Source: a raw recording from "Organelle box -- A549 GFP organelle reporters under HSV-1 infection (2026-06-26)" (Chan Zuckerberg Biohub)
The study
Live A549 human lung adenocarcinoma cells, each well carrying one GFP-tagged organelle marker, are filmed uninfected or infected with mCherry-tagged herpes simplex virus 1 (HSV-1) at MOI 3, on a spinning-disk confocal.

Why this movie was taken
It is one of 32 infected fields (wells B5, C5) with this marker, beside 9 uninfected fields (well A5), in a collection pairing organelle reporters with infection. It was not chosen for what it shows and may be uneventful. This field is in infected well C5. Top left: GFP-tagged G3BP1, a stress granule marker (maximum projection, which may not span the cells' whole depth). Top right: label-free phase, one plane. Bottom left: the virus's mCherry, which fills infected cells, one plane. Bottom right: Hoechst (DNA), one plane. Seven frames, at 0, 3, 6, 9, 12, 15 and 18 h after virus was added; 0.352 µm per pixel. Contrast is fixed, gamma 0.7; the brightest parts can saturate. Bleaching, drift and focus are uncorrected. Cells can move, divide or detach unseen between frames; fields of one well may overlap.

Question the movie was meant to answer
Do G3BP1 distribution and brightness, cell shape, DNA staining and viral mCherry change over 18 h after virus is added, and if so when and in which cells?

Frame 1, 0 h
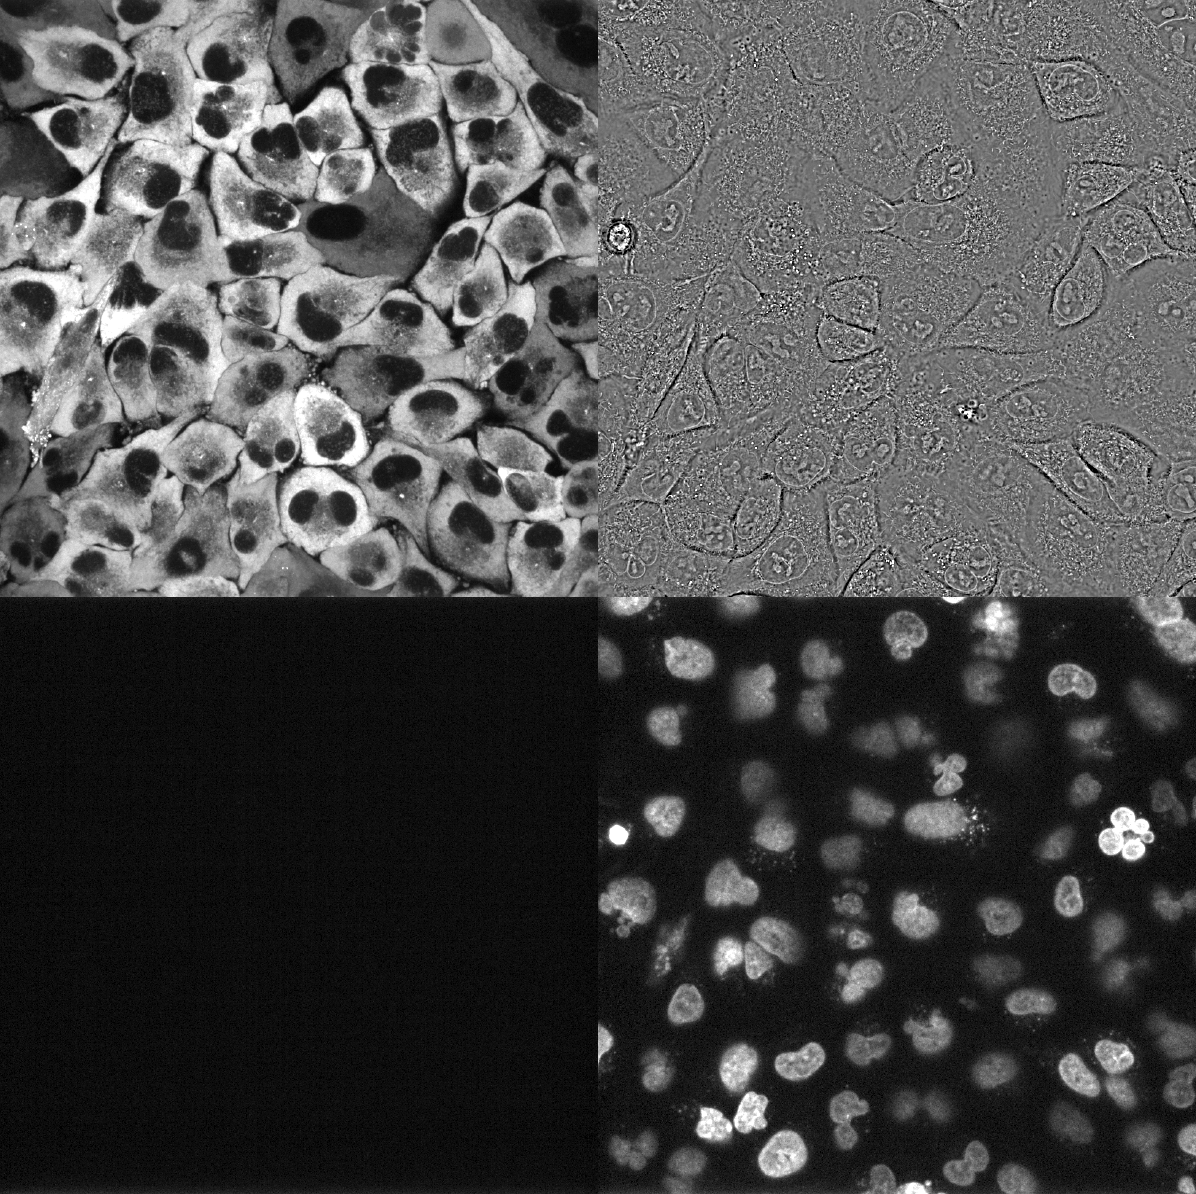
These A549 cells form a nearly confluent epithelial sheet, and they are at their pre-expression baseline. G3BP1 is a cytosolic RNA-binding protein. When stress stalls translation, often through PKR or another kinase phosphorylating eIF2α, G3BP1 condenses with untranslated mRNA into stress granules. HSV-1 delivers its genome to the nucleus, and double-stranded RNA made later could activate PKR. In other work, though, viral ICP34.5, Us11 and the RNase vhs largely hold this response down, so the experiment asks which side prevails, and in which cells.

For now G3BP1 is mostly diffuse through the cytoplasm and excluded from nuclei, as expected of cells that are translating. Its level differs widely between neighbours, probably from unequal reporter expression. A few cells carry small bright puncta, most obviously at one end of a thin, elongated cell; these predate any viral effect and could be vesicles, debris or sporadic granules. No mCherry is detectable, as expected before viral genes are expressed.

The cells are flat, with clear nucleoli in phase. Many nuclei are already lobed, paired or accompanied by small fragments, and a few are compact and very bright, including a multi-lobed cluster and a rounded, probably dying cell. Irregular nuclei alone therefore cannot be read later as infection damage.

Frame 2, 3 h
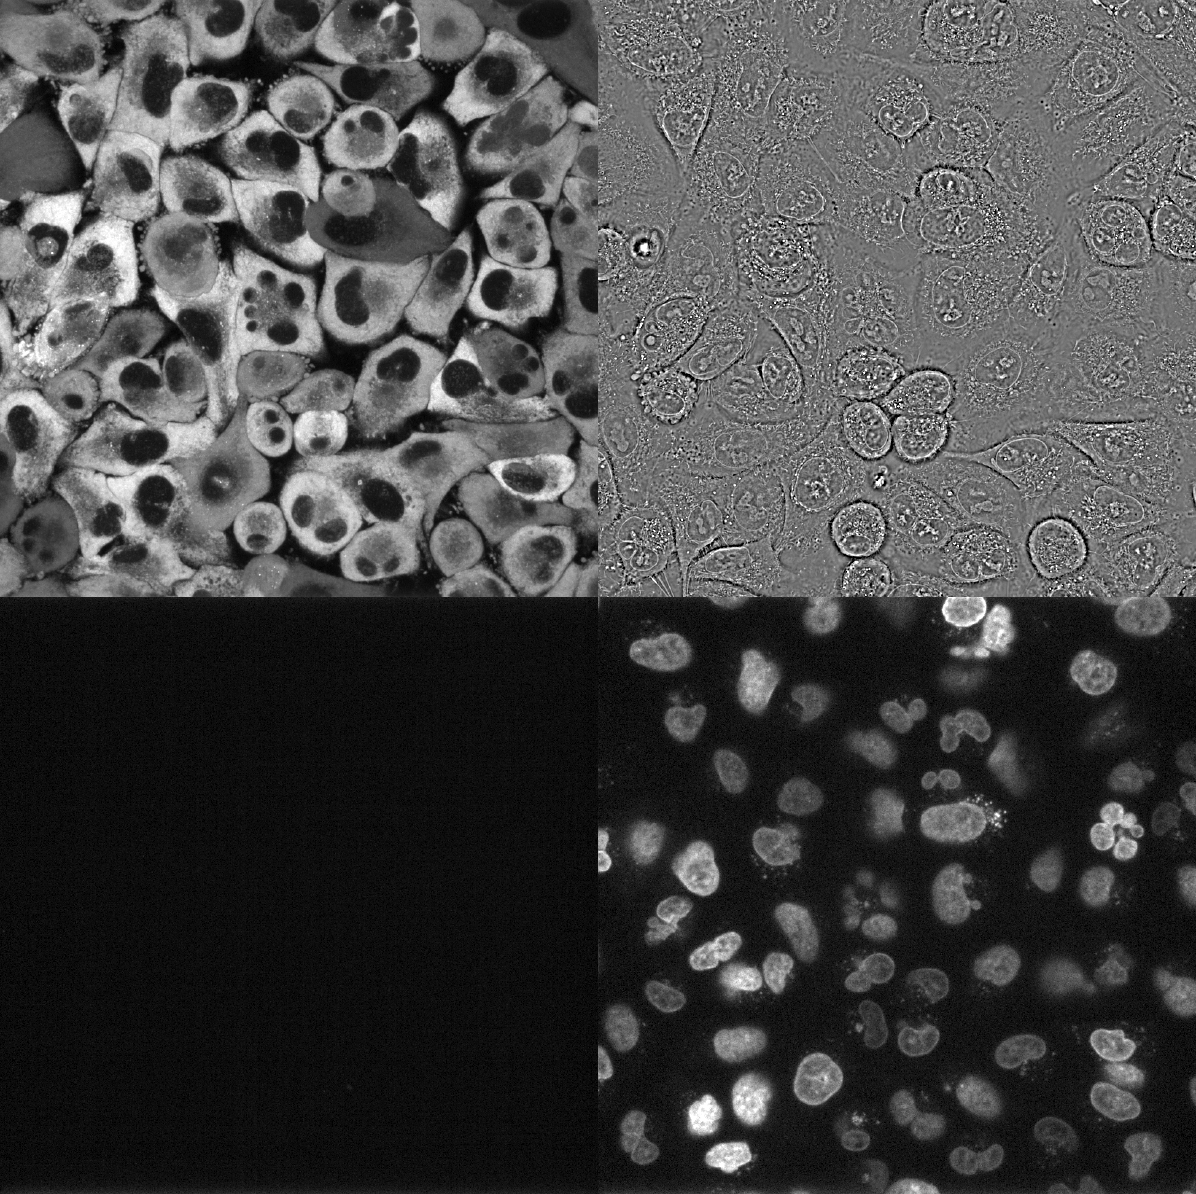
The sheet is loosening as many A549 cells pull in their edges and become taller, well before any viral reporter is detectable. Cells that were flat and tightly joined now have gaps between them, and several are round with thick phase borders, including a cluster of four. Small G3BP1-positive beads fringe some retracting cells, probably retraction remnants or blebs. Most rounded cells keep interphase nuclei, which argues against mitosis as the main cause. In the uninfected fields examined, cells at 3 h stay flat and gain ground rather than losing it, so early viral effects on the cytoskeleton and adhesion are the favoured cause. Those fields started sparser, however, and a difference in handling between wells is not excluded.

G3BP1 remains largely diffuse and outside nuclei, with no widespread stress granules. So either no strong translation-stalling stress has arisen or the response is being restrained. Sparse puncta persist much as before. Undetectable mCherry does not exclude infection, since reporter synthesis and maturation take time. The multi-lobed nuclear cluster now sits in an intact cell, suggesting long-standing nuclear fragmentation rather than death.

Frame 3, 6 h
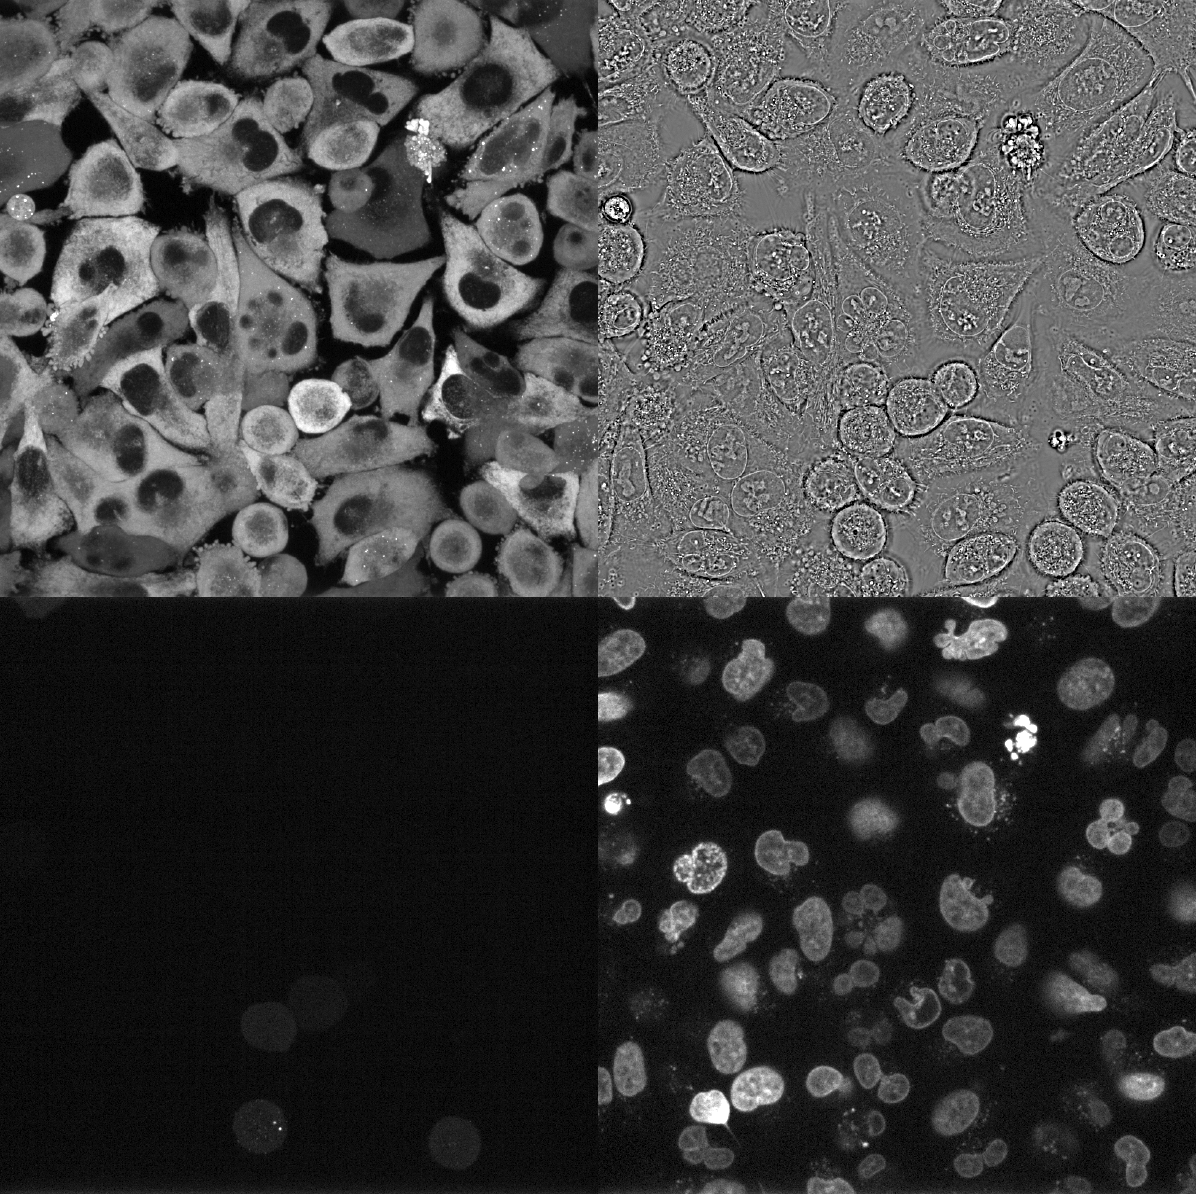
The first cells have crossed into detectable viral gene expression: mCherry now faintly fills at least four, and all of the clear ones are round with thick phase borders. One of them already holds a few compact mCherry foci, of unknown nature. Round cells already occupied much the same places at 3 h, including the cluster of four, so rounding probably preceded the reporter there. This favours an early viral effect on adhesion and the cytoskeleton for those cells, but other rounded cells remain mCherry-negative, being either slower or rounded for another reason.

The mCherry-positive cells keep smooth, diffuse G3BP1, with no obvious stress granules. The virus may be restraining the response, or the trigger may not have built up yet. Scattered puncta are clearer in a few mCherry-negative cells, too sparse to call a stress response. G3BP1 has dimmed across the sheet, by about a fifth since 0 h, although most cells are still mCherry-negative. Uninfected fields do not dim over these 6 h, so bleaching is an unlikely main cause. Host shutoff is plausible, since vhs arrives inside the virion and needs no new viral expression, but nothing here reports it.

Gaps have widened, and one shrunken body with fragmented, intensely Hoechst-stained DNA is a dead cell, without evidence that virus killed it. Another nucleus shows coarse chromatin clumps but no mCherry.

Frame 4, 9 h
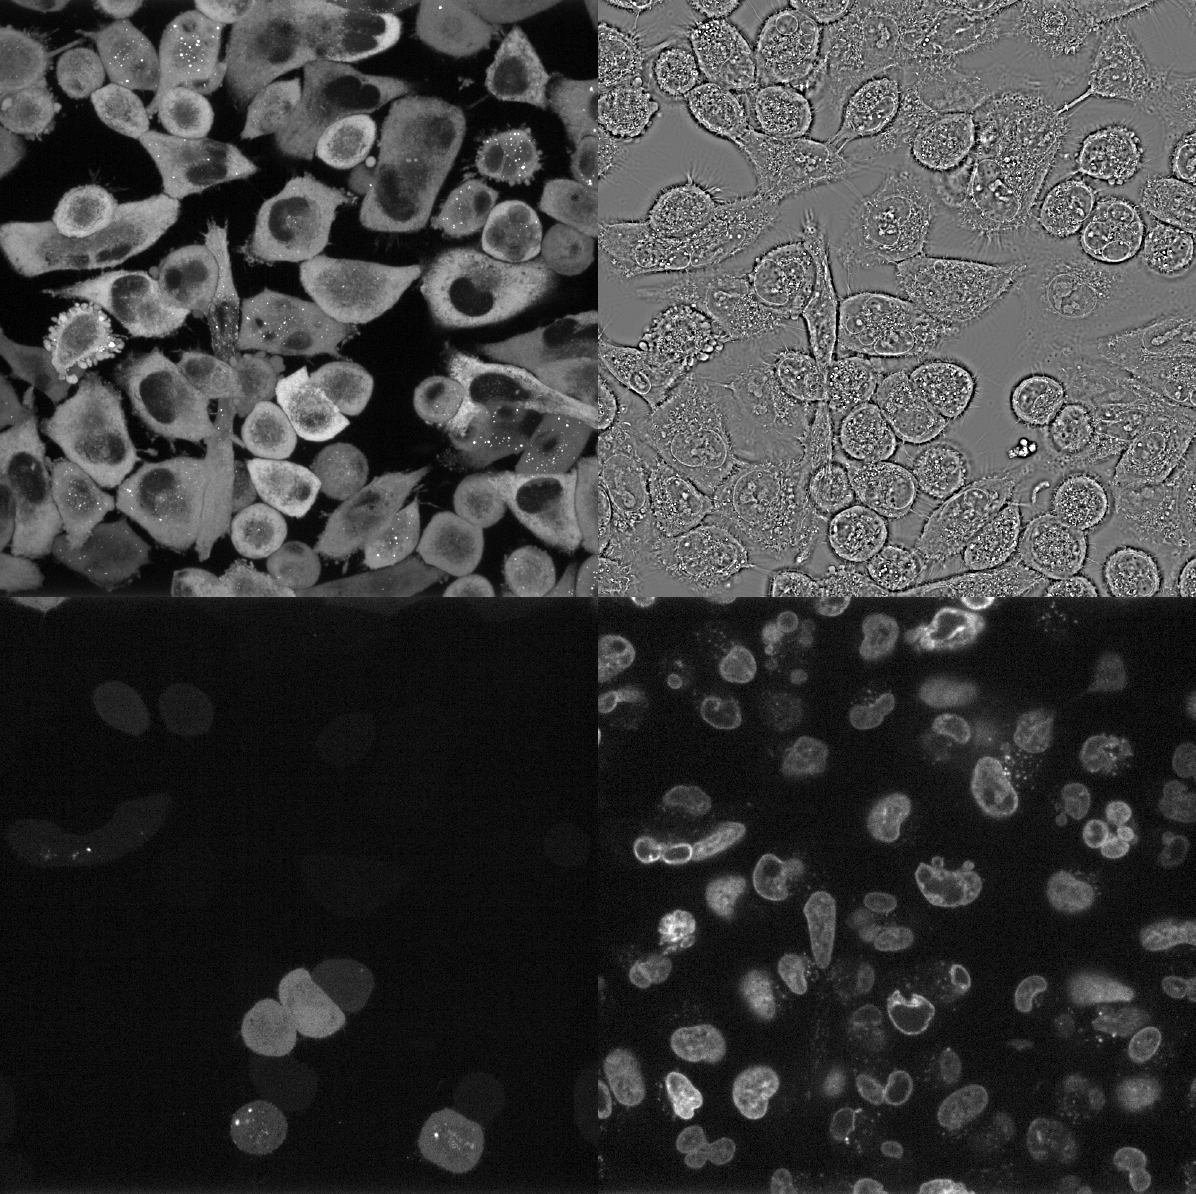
Infection is now spreading and strengthening: about a dozen A549 cells carry mCherry, and those first positive at 6 h are much brighter, so viral expression is rising within cells while slower cells catch up. One elongated, still-spread cell is now positive, so rounding is not a prerequisite for expression. More positive cells now hold compact mCherry foci, of unknown nature.

The sheet loses more ground in this interval than before, its coverage falling from about 91% of the field to 76% as cells retract, most of them still mCherry-negative.

In several positive cells, Hoechst-stained DNA forms a rim around a dark interior, most clearly in one of the brightest, where it was already hinted at 6 h. Growing viral replication compartments probably push host chromatin outward, as in other HSV-1 work (PMC6832731).

G3BP1 puncta have become more numerous, but mainly in mCherry-negative cells, where they are about three times as dense per cell area; strongly positive cells stay mostly smooth. This suits viral restraint of stress granules, though the puncta are sparse and may not be granules. The brightest mCherry cells still hold abundant G3BP1, but the brighter of the central pair has already dimmed since 6 h, so some loss may have begun.

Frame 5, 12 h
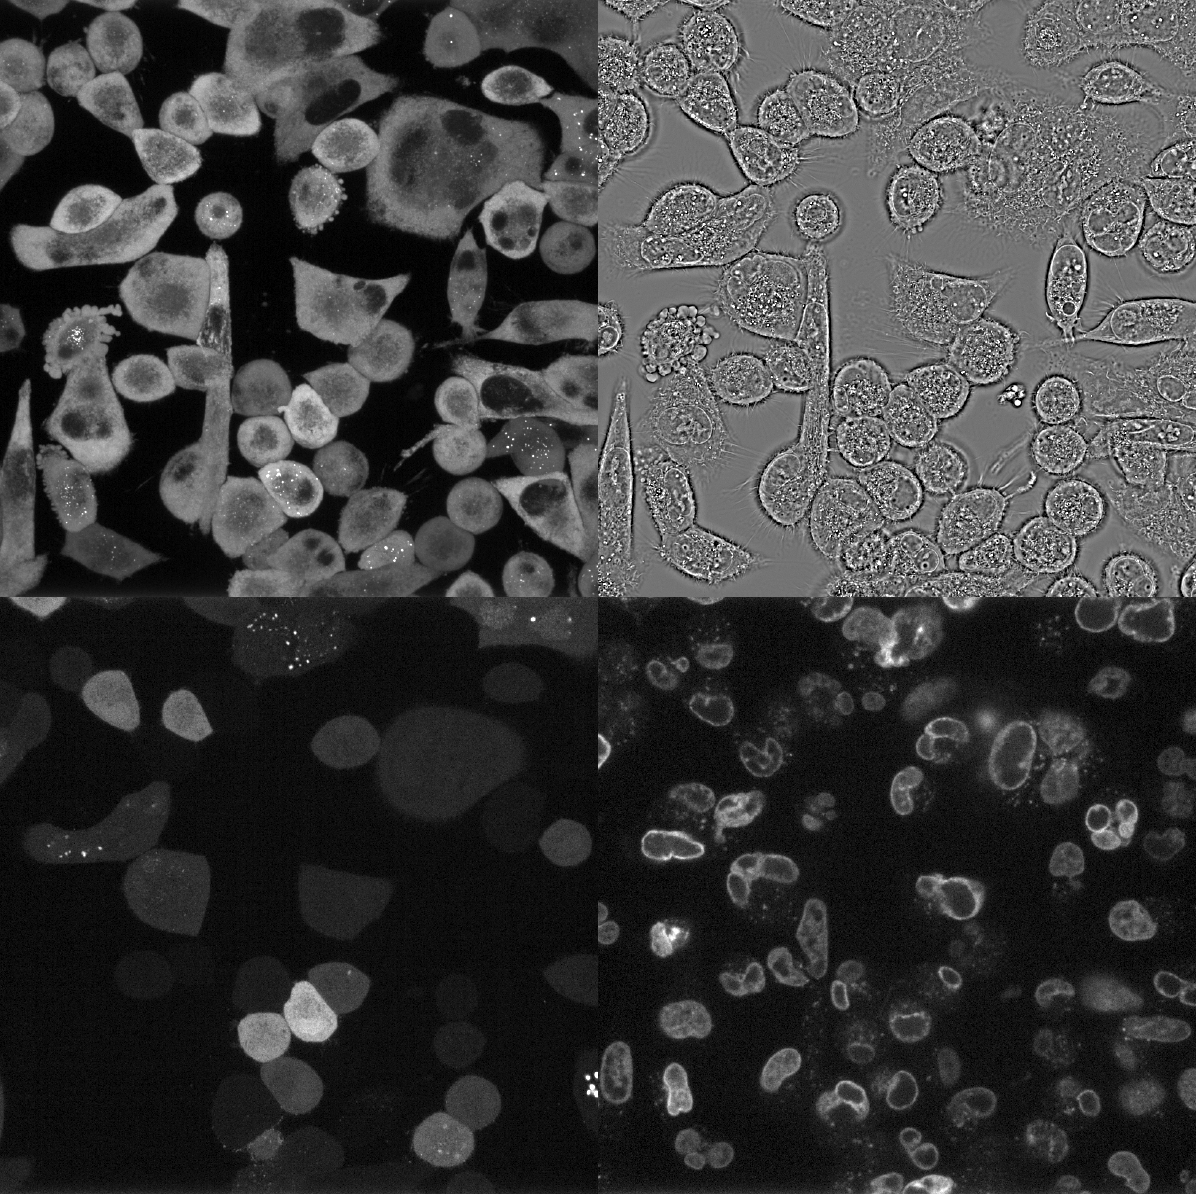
Viral expression is becoming the majority state: well over twenty A549 cells now carry mCherry, about half the cell-covered area, many only faintly. Cells dim at 9 h have brightened strongly, including a pair near the sheet's upper edge, and spread cells are turning positive too, among them a very large multinucleate one. That cell had two nuclei at 9 h and now has three, while two punctate neighbours beside it are gone from their places and puncta appear inside it. Fusion with a neighbour, or engulfment, is therefore likelier than spreading alone, though three-hour gaps hide the event. One round, focus-bearing positive cell from 9 h is no longer intact in its place; a smaller mCherry body with foci lies there, so it has probably shrunk beneath a neighbour.

Hoechst rims around dark interiors are now common, even around individual lobes of the multi-lobed nucleus, as expected if replication compartments are displacing chromatin, though not every rimmed nucleus is necessarily infected. In the giant cell the largest nucleus is rimmed and the two smaller ones, less sharply in plane, are not, as if nuclei at different stages now share a cytoplasm.

G3BP1 stays diffuse in most positive cells, but one moderately positive cell, nearly smooth at 9 h, now contains bright cytoplasmic puncta. Restraint is therefore not absolute, if these are stress granules. A blebbing, mCherry-negative cell with condensed DNA has also gathered central puncta, perhaps as it dies. Rounding and retraction continue.

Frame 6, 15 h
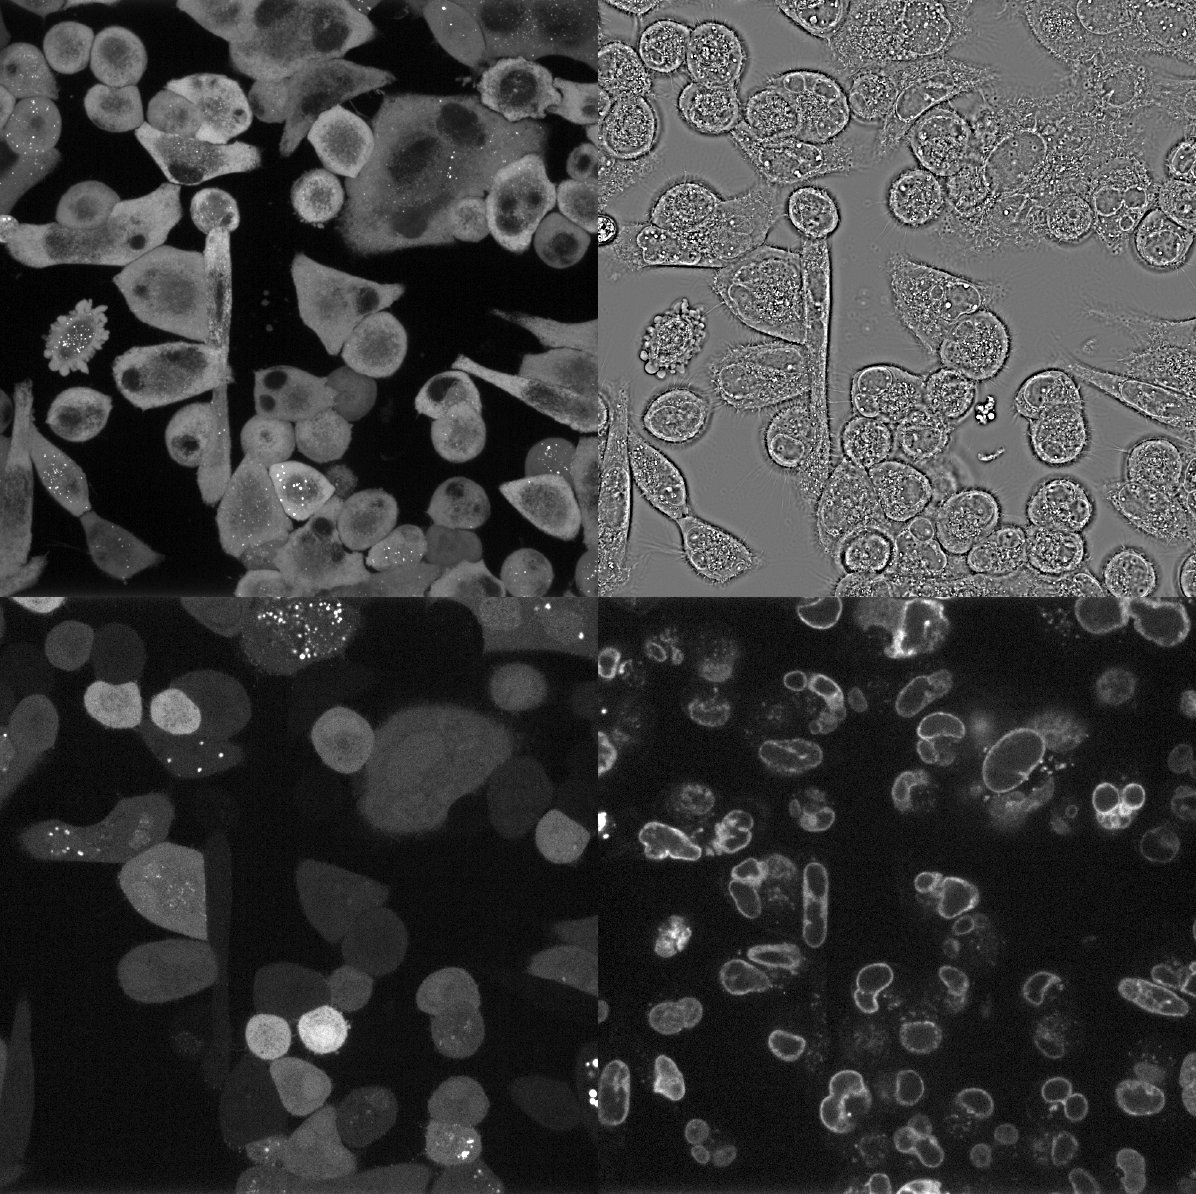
Infection is now in its late phase in much of the sheet: most A549 cells carry mCherry, and several that were faint at 12 h have brightened, including the giant multinucleate cell. Even a thin, spindle-shaped cell that was negative until now is faintly positive. Hoechst-stained chromatin forms thinner rims around dark interiors, consistent with expanding replication compartments.

G3BP1 is now being lost from strong mCherry expressers, but unevenly. In the brightest cell of the central pair it has fallen by almost half since 12 h, and one cell of the pair near the sheet's upper edge has dimmed by about a fifth, while their partners have changed little and many neighbours stay bright. Viral shutoff combined with protein turnover is plausible. Bleaching would not be so selective, and uninfected fields hold their G3BP1 brightness. The brightest cell has also become smaller, which should concentrate the protein rather than dilute it.

The moderately positive cell with G3BP1 puncta keeps them, so they are a lasting state there, while most positive cells remain largely diffuse. mCherry foci have multiplied in one upper cell, their nature still unknown. Some positive cells have spread again, so rounding is not one-way. The blebbing, mCherry-negative cell, which by position is probably the elongated cell that carried puncta at 0 h, persists with condensed DNA.

